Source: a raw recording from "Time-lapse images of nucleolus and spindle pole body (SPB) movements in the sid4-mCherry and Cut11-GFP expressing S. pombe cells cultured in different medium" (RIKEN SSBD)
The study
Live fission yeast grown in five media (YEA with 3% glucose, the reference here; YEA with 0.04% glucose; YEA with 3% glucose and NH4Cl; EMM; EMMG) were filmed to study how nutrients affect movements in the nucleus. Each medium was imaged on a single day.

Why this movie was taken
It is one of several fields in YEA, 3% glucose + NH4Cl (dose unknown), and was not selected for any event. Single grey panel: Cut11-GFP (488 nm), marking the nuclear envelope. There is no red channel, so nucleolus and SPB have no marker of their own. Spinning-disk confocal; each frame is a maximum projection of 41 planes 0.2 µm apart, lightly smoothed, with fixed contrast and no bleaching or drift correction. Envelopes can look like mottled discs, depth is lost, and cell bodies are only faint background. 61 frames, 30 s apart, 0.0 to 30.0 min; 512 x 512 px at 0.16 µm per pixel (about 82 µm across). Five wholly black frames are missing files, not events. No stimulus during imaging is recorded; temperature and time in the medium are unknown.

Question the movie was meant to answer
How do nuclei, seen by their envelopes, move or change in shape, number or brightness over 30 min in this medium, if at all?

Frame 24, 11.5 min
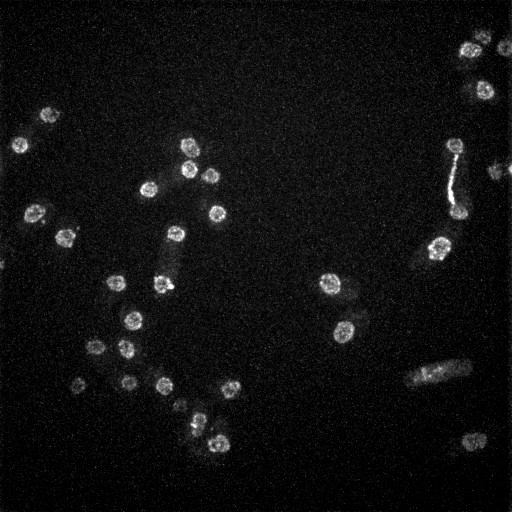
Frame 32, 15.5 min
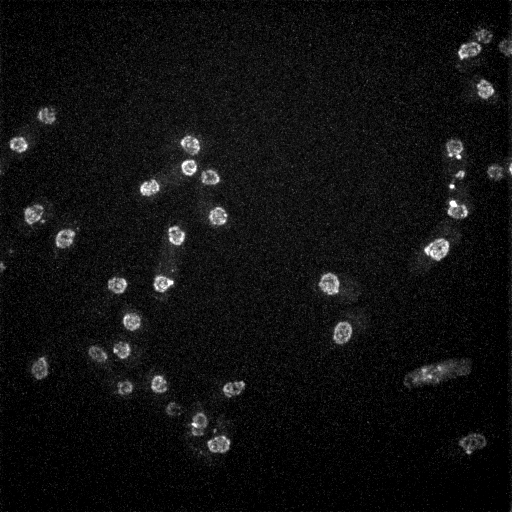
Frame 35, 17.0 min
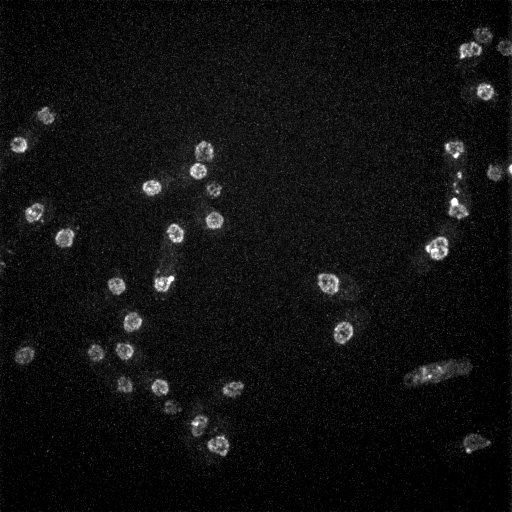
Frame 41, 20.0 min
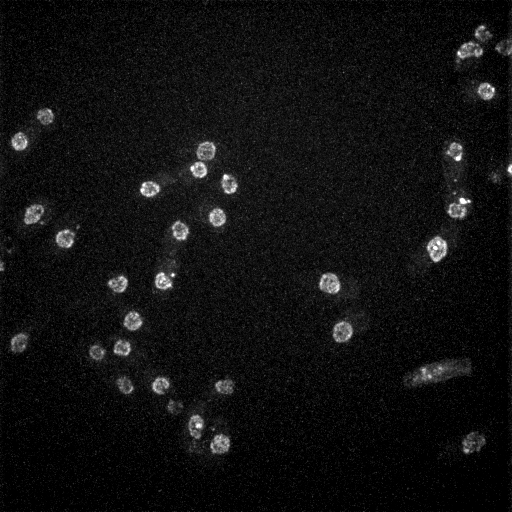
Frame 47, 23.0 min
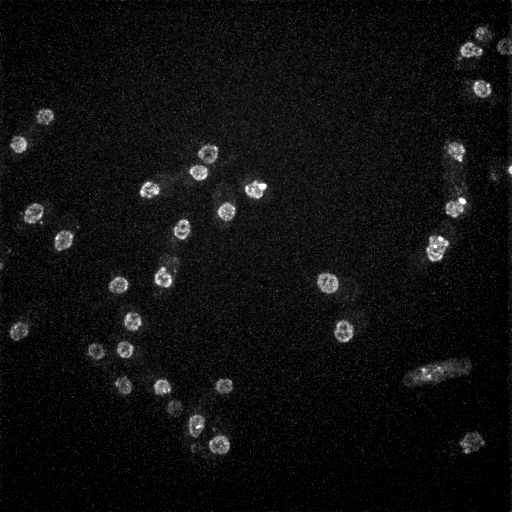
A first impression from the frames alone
The bridge breaks first beside one daughter, then fragments into a row of Cut11 beads that last for minutes. Seen: the bridge is continuous at 12.0 min, has an off-centre gap at 12.5 min and several gaps with the widest near the centre at 13.5 min. Separate foci remain from 14.5 min and dwindle to one speck by 20.0 min. Established: cited work (PMC9018073) describes local opening at the bridge centre with pore removal. Inference: the rest of the tube may pearl into vesicle-like beads once the spindle no longer supports it, or pores may cluster in a membrane that is still continuous. A near-end first break and beads lasting several minutes are not explained by a single central opening.

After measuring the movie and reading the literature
Nuclear bridge breaks into beads, often mid-bridge first
When a fission yeast nucleus splits, the thin bridge between its halves breaks into glowing pieces; in 7 of 11 divisions measured here the first complete gap was near the middle, and in 7 of 11 loose specks lasted four minutes or more.

What cannot be tested comes first. With Cut11-GFP alone, at 30 s per frame and with missing frames, neither membrane opening nor pearling nor loss of spindle support can be established. What follows concerns where the label is lost and how long pieces persist.

A dividing fission yeast nucleus is left with a thin bridge that must be opened at the end of anaphase. The first reader saw one bridge break beside a daughter and then bead, and found this hard to reconcile with one central opening.

The beading is real: unbroken at 12.0 min, multiply gapped at 13.5 min, separate foci from 14.5 min, specks at about 20 min. The order needs narrowing. At 12.5 min the site near the upper daughter is a neck holding about 99 grey levels against noise of 9. At 13.5 min it still holds about 75 while the centre is at background. The first complete gap recorded is central, but the frame between is missing and blur hides narrow cuts.

The asymmetry began earlier. A saturated Cut11 body lies in the lower half before any bridge exists and later sits at the lower end of the bridge. Material then gathers in a blob on the lower daughter, lasting to about 26-27 min.

Bridges broke into pieces in 4 of 5 other movies opened, including YEA. Of 11 measured bridges, 7 first gapped fully in the central zone, 2 near an end, 1 depends on threshold and 1 was not timed; an excluded twelfth was already open near an end. Only 4 of the 7 have the preceding frame. Against my reading, the first partial dip was off-centre in all 10 bridges printed, though six lie at the edge of the measured window. Free foci lasted 4 min or more in 7 of 11 (two judged by eye) and 0.5-3 min in 4.

Maximum projection cannot create a gap within the imaged depth, but with smoothing it can hide one, so the order of narrow cuts is its weak point.

The best explanation is known midzone pore removal and opening (nearest opened paper PMC8129912; also), followed by retraction and fragmentation of remnants. Pearling, or clusters in a still continuous membrane, remain possible. The notion that earlier bright bodies prolong clearance fails as a rule: 2 of 4 such bridges were slow and 2 fast. The record has no paper and I did not read the primary reports, so bead persistence cannot be called new.

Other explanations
(A) Pearling of an unsupported tube. For: round beads, spacing mostly 1-2.5 um, pre-break undulations. Tube radius and spindle state are unknown, so untested. About 40% as a contributor; compatible with the main explanation.
(B) Pore/Cut11 clusters in a still continuous membrane. For: the bridge is speckled before breaking and Cut11 is not a general membrane marker; the two mid-zone beads of the main movie drift the same way, towards the lower daughter (kymograph), so independent motion was not shown. Against: stubs shorten onto the daughters. About 30% for the early bead stage.
(C) Focus, projection or bleaching. A maximum over all planes cannot make a gap where signal lies in the imaged 8 um; it could if part of the bridge left that depth, which is unlikely as neighbours stay steady and other bridges repeat it. Under 3% for the gaps as a whole. The frame-26 dip may be uneven label: about 30%.
(D) Near-end scission first in this cell. Frame 27 is missing and narrow cuts are blurred; two other cells do it. About 25%.
(E) NH4Cl effect. The YEA field also fragments; no rate was compared. Under 5% as a requirement.

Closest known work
Nearest opened: PMC8129912 (review, passages). Same: pores disassemble at the centre of the S. pombe bridge, the membrane is fenestrated, Les1 limits the opening, stalk tips are sealed. Differs: no bead lifetimes or off-centre gaps in the passages read.
PMC9018073 (passages): local disassembly at the bridge, Les1 stalks, Cut11-mCherry kymographs; about microtubules. Cites the primary reports (Dey 2020, Lucena 2015, Exposito-Serrano 2020), which my searches did not return and I did not read.
PMC11148042 (passages): sequential dismantling of midregion pores triggers local breakdown; the term Cut11 gave no passage.
PMC11228871 (passages): pore loss hastens midregion breakdown; genetic.
PMC13169360 (passages): Alx1 goes to the SPB-associated envelope hole, not to an envelope tail.
Left over as possibly new: only the persistence of remnant foci and the minority of off-centre first gaps, both possibly visible in the unread primary papers.

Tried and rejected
First persistence score (any focus above 60) picked up daughters; replaced by a straightened-tube measure. That measure is unreliable for two cells: nh4_A (12.0 min or more) has a neighbouring nucleus beside the bridge, and by eye its last free bead is near frame 29, about 6.5 min; yea_H (13.5 min) has a false first gap at frame 34, breakage by eye about frames 42-45. nh3_D scores 0.5 min, but faint foci near one daughter remain to about frame 29-30 by eye. nh4_R excluded from timing. The call-31 printout was cut off in yea_G, so yea_H and yea_I rest on a check alone. My earlier statement that beads move independently is withdrawn; they were not tracked. Bridge Cut11 total not measured (40-60 saturated pixels). Spacing test of pearling abandoned. No statistical test of medium.

